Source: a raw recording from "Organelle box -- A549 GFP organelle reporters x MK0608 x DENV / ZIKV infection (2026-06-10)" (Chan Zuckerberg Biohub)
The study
Live A549 human lung adenocarcinoma cells, each well carrying one GFP organelle marker and one mCherry virus reporter, are filmed with or without dengue or Zika virus, and with MK-0608 (an inhibitor of viral genome replication) or its solvent DMSO.

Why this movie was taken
It is one of 16 fields of well C6, Zika virus with DMSO. Other wells with this marker are Zika with 30 µM MK-0608, and uninfected with either treatment. Top left: GFP-G3BP1, a stress granule marker. Top right: label-free phase, one plane. Bottom left: mCherry pAL17, a ZIKV translocation sensor; from general knowledge, such sensors are anchored in the endoplasmic reticulum and move to the nucleus if cut by the viral protease. Bottom right: merge, GFP green, mCherry magenta. Spinning-disk confocal, 0.352 µm per pixel. Four frames, at 0, 6, 12 and 18 h after the first; filming began a few hours after virus was added, dose not given. GFP is a maximum projection that may not span the whole cell depth. Fluorescence is shown at gamma 0.7 and may saturate; bleaching, drift and focus are uncorrected. Cells can move, divide or detach unseen between frames.

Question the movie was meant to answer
Do the distributions of G3BP1 and the sensor, or the cells' appearance, change over 18 h in this Zika-infected, vehicle-treated well, and if so when and in which cells?

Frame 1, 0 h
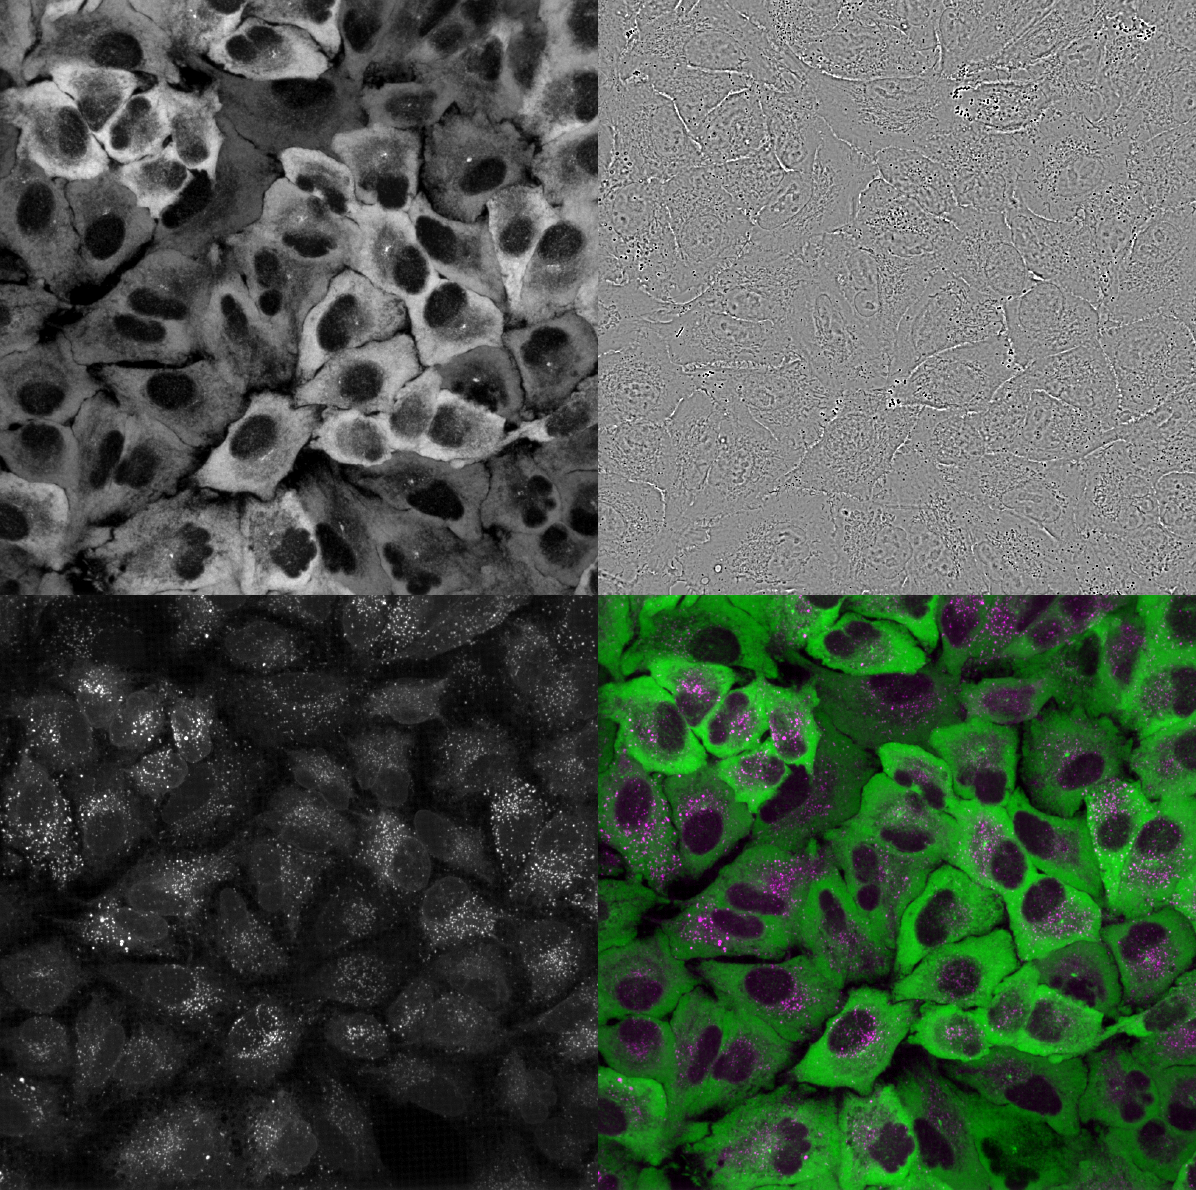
These A549 lung cells host two reporters that respond to different stages of Zika infection. G3BP1 is an RNA-binding protein normally spread through the cytosol; when translation initiation stalls, it condenses with released mRNAs into stress granules. Zika RNA is translated at the ER, where the viral protease NS2B-NS3 cuts the polyprotein. If the sensor works as such designs do, that protease also frees its mCherry to enter nuclei. With only DMSO present, viral replication is not drug-inhibited, so the movie asks whether protease activity appears and whether G3BP1 condenses; in other work, flaviviruses often suppress stress granules.

At this point the cells show no clear response. G3BP1 is diffuse in the cytoplasm and largely excluded from nuclei, at levels that differ between cells, probably through unequal expression. Several cells hold one or a few tiny juxtanuclear G3BP1 spots, too few to resemble a full stress granule response. The sensor forms perinuclear puncta over a dim background, perhaps mCherry accumulating in lysosomes, and no nucleus is strongly filled; the faint signal over some nuclei sets the baseline. The cells are flat and nearly confluent, some with lobed or paired nuclei, and none is obviously rounding. Virus may already be inside, but protease activity is not yet evident.

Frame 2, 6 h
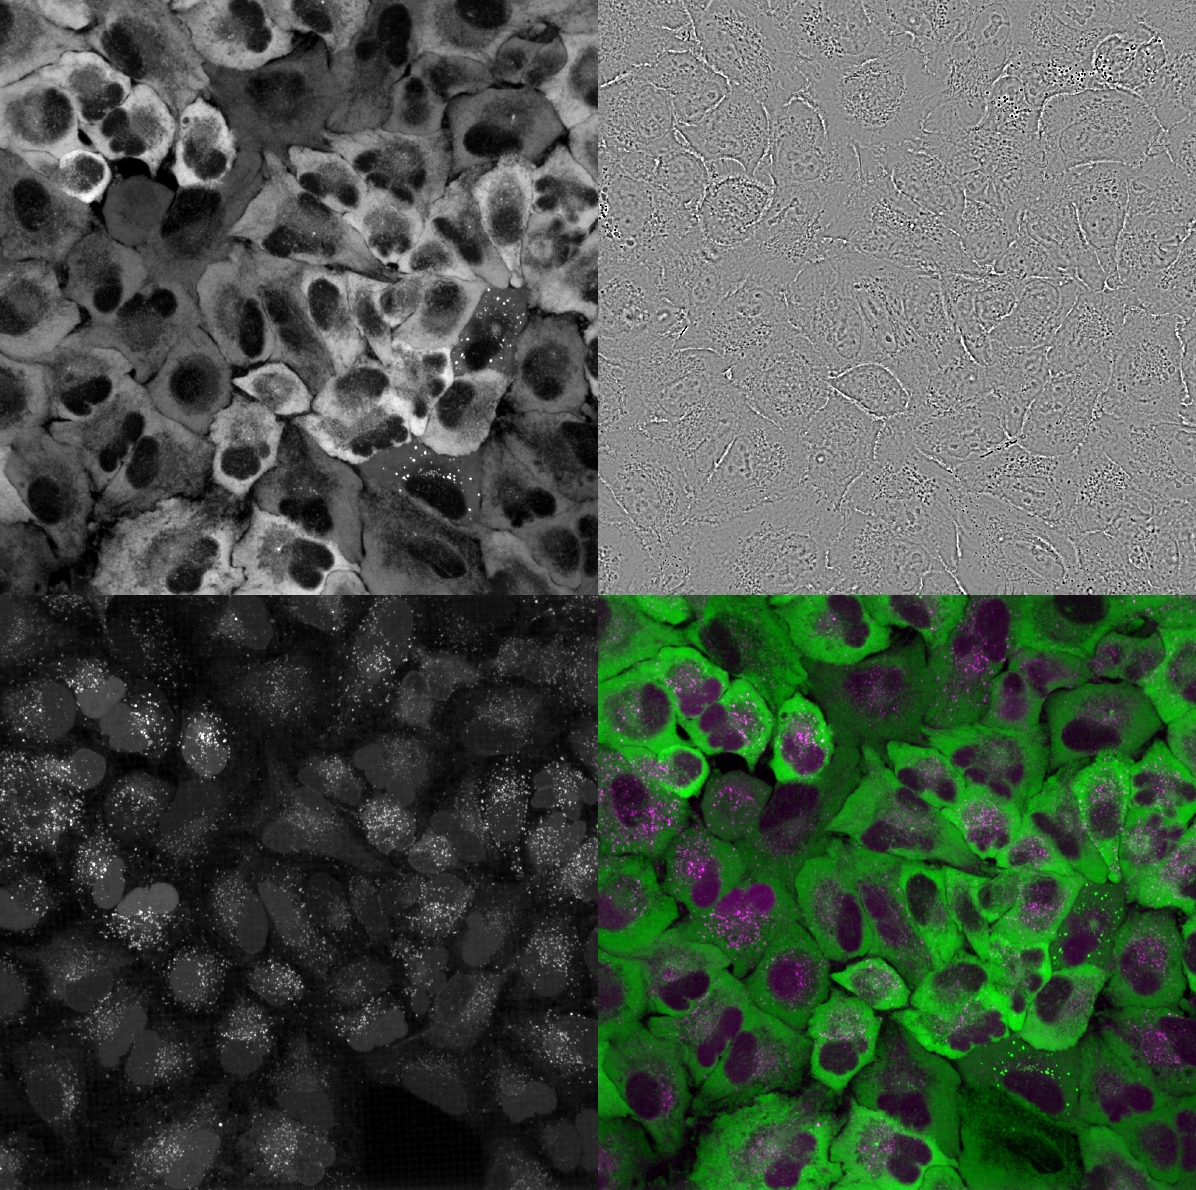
Viral protease activity has probably begun in many cells: the sensor is now filling nuclei smoothly, most clearly a lobed nucleus left of centre, while its perinuclear puncta persist. Entry is still modest, with nuclei averaging about 1.6 times their surrounding cytoplasm against 1.1 at the start. Uninfected wells show no such rise over the same time, so leak or simple accumulation is unlikely, and Zika polyprotein is probably being made and cut.

G3BP1 stays diffuse in nearly all of these cells, but two cells right of and below centre now carry dozens of small, round cytoplasmic granules. They may be stress granules, formed when translation initiation stalls, or RNase L-dependent bodies, the smaller G3BP1 assemblies that A549 cells with active RNase L form instead when they sense double-stranded RNA [PMC7008361]. Neither cell has an especially bright sensor nucleus, but sensor level varies between cells, so two cells cannot show whether the responses exclude each other. One of them, and a cell just above it, also holds a faint G3BP1 ring beside the nucleus.

Many nuclei are lobed or bent around a juxtanuclear zone, but uninfected cells look much the same, so nuclear shape alone does not report viral replication sites. One cell at upper left has rounded up with G3BP1 spread throughout and no clear nuclear exclusion, as rounded uninfected cells also do; it is probably dividing. The layer remains intact.

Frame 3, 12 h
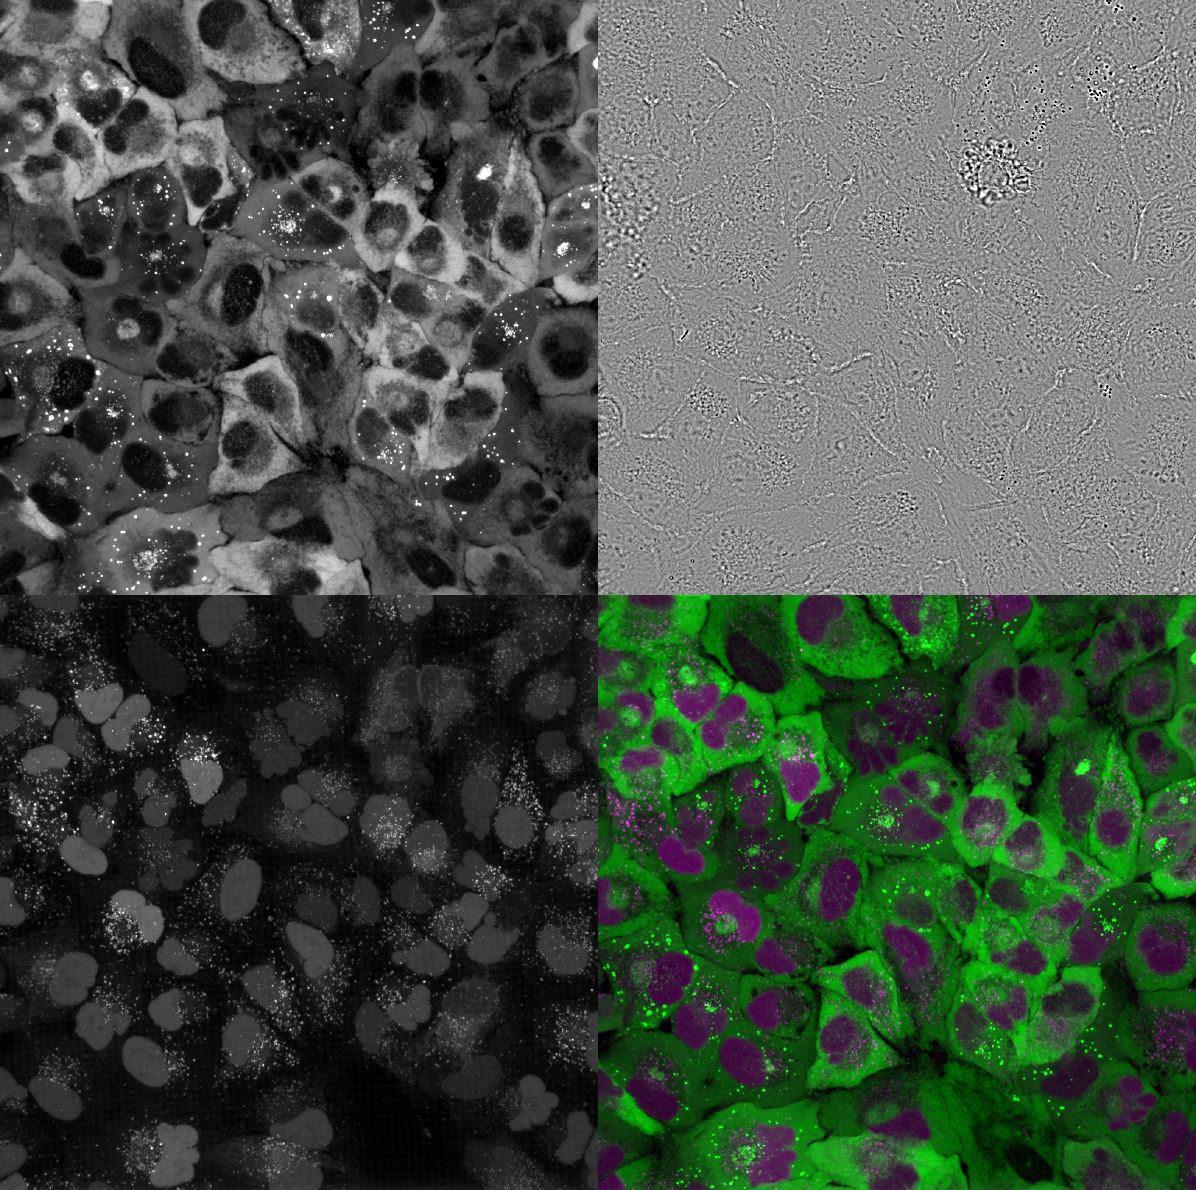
Infection appears to have moved from early protease activity to a widespread G3BP1 response. Sensor now fills most nuclei, at about three times the surrounding cytoplasm against 1.6 at 6 h, and the cytoplasm has dimmed as nuclei brightened. That is redistribution, as expected if NS2B-NS3 keeps cutting it; uninfected nuclei stay near their starting level. A pair of cells above centre still shows the sensor as an ER-like haze with a nuclear rim, and their G3BP1 is diffuse, so infection probably reached them later or not yet.

G3BP1 has condensed in well over a dozen cells, bright spots increasing more than fivefold, and the two earlier responders appear to have kept their granules. Many of these cells have sensor-filled nuclei, so any viral suppression of granules is incomplete or delayed. The granules are mostly under 1 µm and round, which leaves RNase L-dependent bodies as likely as stress granules. Yet the lobed cell left of centre, among the strongest for sensor, has mainly a juxtanuclear G3BP1 patch and few scattered granules.

G3BP1 clusters or rings now occupy the bays of many bent or petal-like nuclei. Uninfected cells have such bays but not the rings. These may be granules gathered near the centrosome, or G3BP1 recruited to replication zones; in other work G3BP1 colocalises with double-stranded RNA in Zika-infected cells [PMC6613768]. One cell above centre is now rounded and blebbed, probably dying, while most remain spread.

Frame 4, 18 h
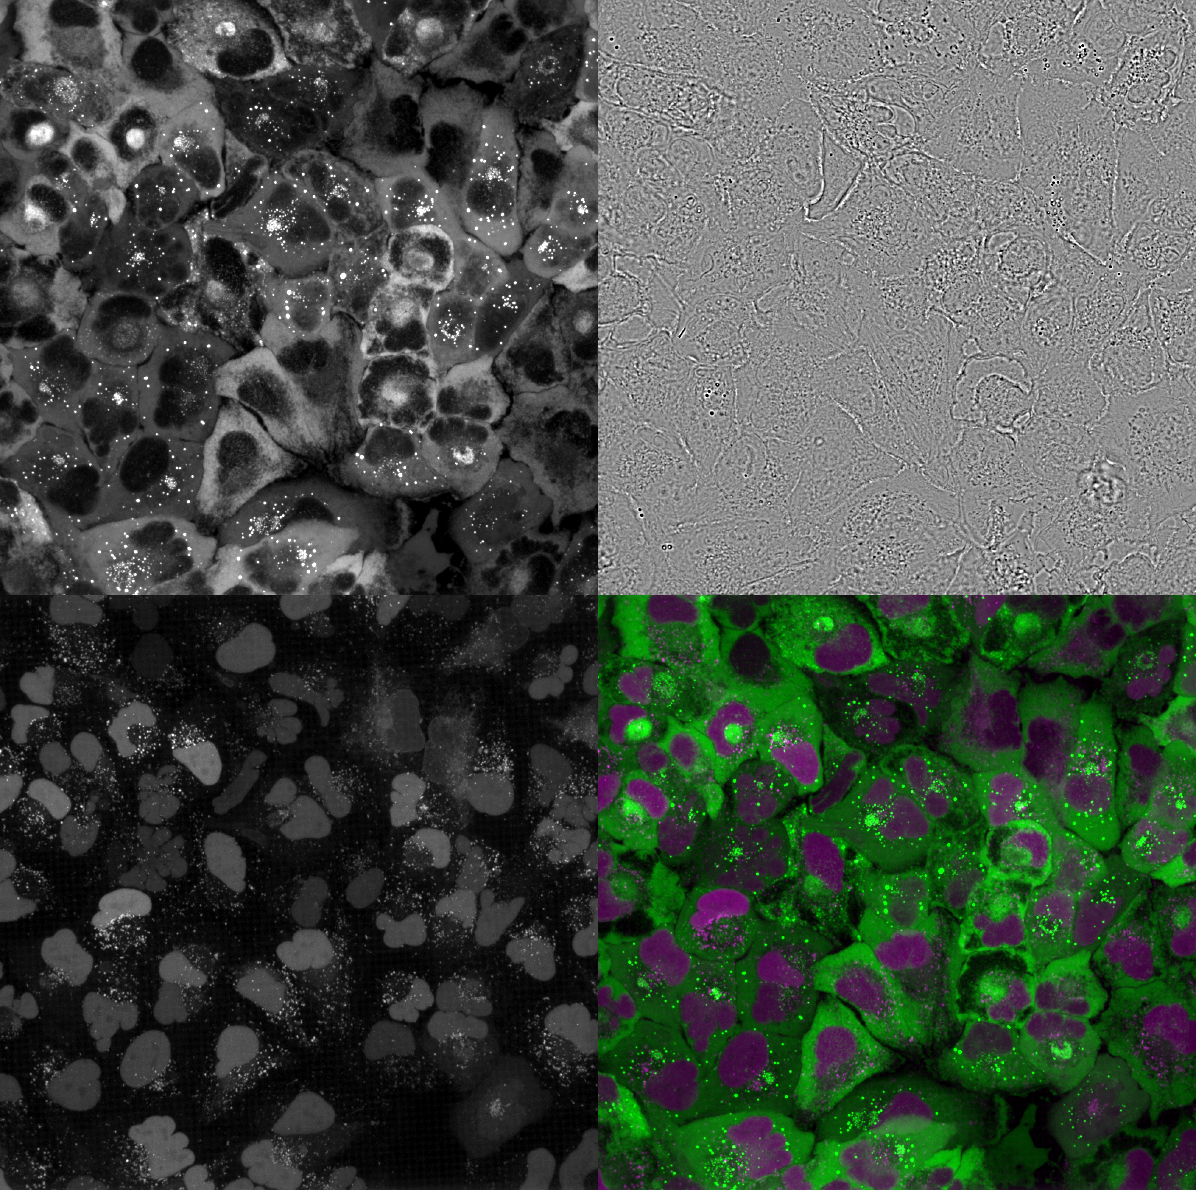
The G3BP1 response has spread through more of the layer, while some cells are entering cytopathic change. Cells below centre that had diffuse G3BP1 at 12 h now carry dozens of granules, and bright spots across the field have nearly doubled. Translation initiation may have stalled there, or RNase L may be cutting RNA; G3BP1 alone cannot say which. Sensor nuclei stand out further, at about five times their cytoplasm against three at 12 h, so protease activity has probably continued.

The response remains uneven. A neighbouring pair near the centre keeps diffuse G3BP1 despite sensor-positive nuclei. In the strong-sensor cell left of centre, the nucleus is now a crescent around a rounded zone, and its compact G3BP1 patch has loosened into a faint ring with few granules. Three cells at upper left instead hold dense juxtanuclear G3BP1 masses, either fused granules or protein recruited to replication zones.

Several cells right of centre have rounded up, with G3BP1 excluded from a broad zone extending beyond the nucleus. In the label-free view some of these zones are clear, smooth-edged crescents, so large vacuoles have formed; similar ones lie near the upper centre. In other work Zika causes such vacuolation with swollen ER, as in paraptosis-like death [PMC7508361]. The blebbed cell is no longer at its earlier site and may have detached; gaps are opening at lower right, where a refractile, probably dying body lies over the layer. Uninfected cells filmed equally long show neither granule-filled cytoplasm nor these vacuoles, so infection is the likely cause.

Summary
Zika RNA is translated at the ER, where NS2B-NS3 cuts the viral polyprotein and, if the sensor works as such designs do, frees mCherry to enter nuclei. G3BP1 reports a host response: it condenses with mRNAs when translation initiation stalls, and also enters smaller bodies when RNase L is active. At 0 h, G3BP1 was mostly diffuse and the sensor formed perinuclear puncta over a dim background. By 6 h, many nuclei had gained some sensor, but only two cells carried abundant G3BP1 granules. By 12 h, most nuclei were sensor-filled and their cytoplasm was darker while total sensor barely changed, which shows redistribution. Well over a dozen cells now held granules, and one cell was rounded and blebbed. By 18 h, granules had spread to more cells, several cells had rounded up, large clear vacuoles had formed around some nuclei and gaps had opened. Probably, viral protein production preceded the widespread host response and then cell damage, although some sensor-positive cells kept diffuse G3BP1.

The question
Yes, all three readouts change. The nucleus-to-cytoplasm sensor ratio rises from about 1.1 to 1.6, 3 and 5 at 0, 6, 12 and 18 h. G3BP1 condenses in two cells right of and below centre by 6 h, in many across the layer by 12 h, and in further cells below centre by 18 h; bright spots number about 36, 87, 485 and 875. One cell blebs at 12 h, and several right of centre are rounded or vacuolated at 18 h. One uninfected field with each treatment showed neither sensor entry nor granule-filled cells over 18 h, so leak, crowding and culture stress are unlikely causes. Nuclear lobing occurs there too and is not a reliable sign of infection. In Zika wells with MK-0608, sensor entry was weaker and later, and granules were almost absent at 12 h in one field, with one granule-rich cell in another, before appearing in some cells by 18 h. The response therefore probably depends on viral replication, which the drug seems to slow rather than abolish. Each condition was sampled in one well, six-hour gaps prevent exact onset times, and some cell identities are uncertain.

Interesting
First, the granules are small and round, mostly under 1 µm across. A549 cells with active RNase L form RNase L-dependent bodies rather than stress granules in response to double-stranded RNA [PMC7008361], so these granules need not report stalled initiation. Confidence is low, since the brightest spots saturate and this line's RNase L status is not given. Staining for poly(A)-binding protein and phosphorylated eIF2α, or repeating in RNase L-knockout cells, would separate them. Reporter overexpression alone is unlikely to be the cause: bright uninfected cells stayed diffuse, while the two earliest responders were dim.

Second, G3BP1 forms rings or dense masses in nuclear bays, faintly in two cells at 6 h and clearly at 12 and 18 h. Uninfected fields lack them; their identity is unknown. They could be fused granules near the centrosome or recruitment to replication zones, since G3BP1 colocalises with double-stranded RNA in Zika-infected cells [PMC6613768]. Staining for double-stranded RNA, NS3, ER and centrosome would distinguish these.

Third, sensor entry generally precedes granules across the layer, but the delay varies between cells. Partial viral suppression or differing infection times could explain it; a pair above centre still held ER-like sensor and diffuse G3BP1 at 12 h, which favours staggered infection. Confidence is moderate for the order, low for the mechanism. Tracking cells every 15–30 minutes, then staining for viral RNA, would help.

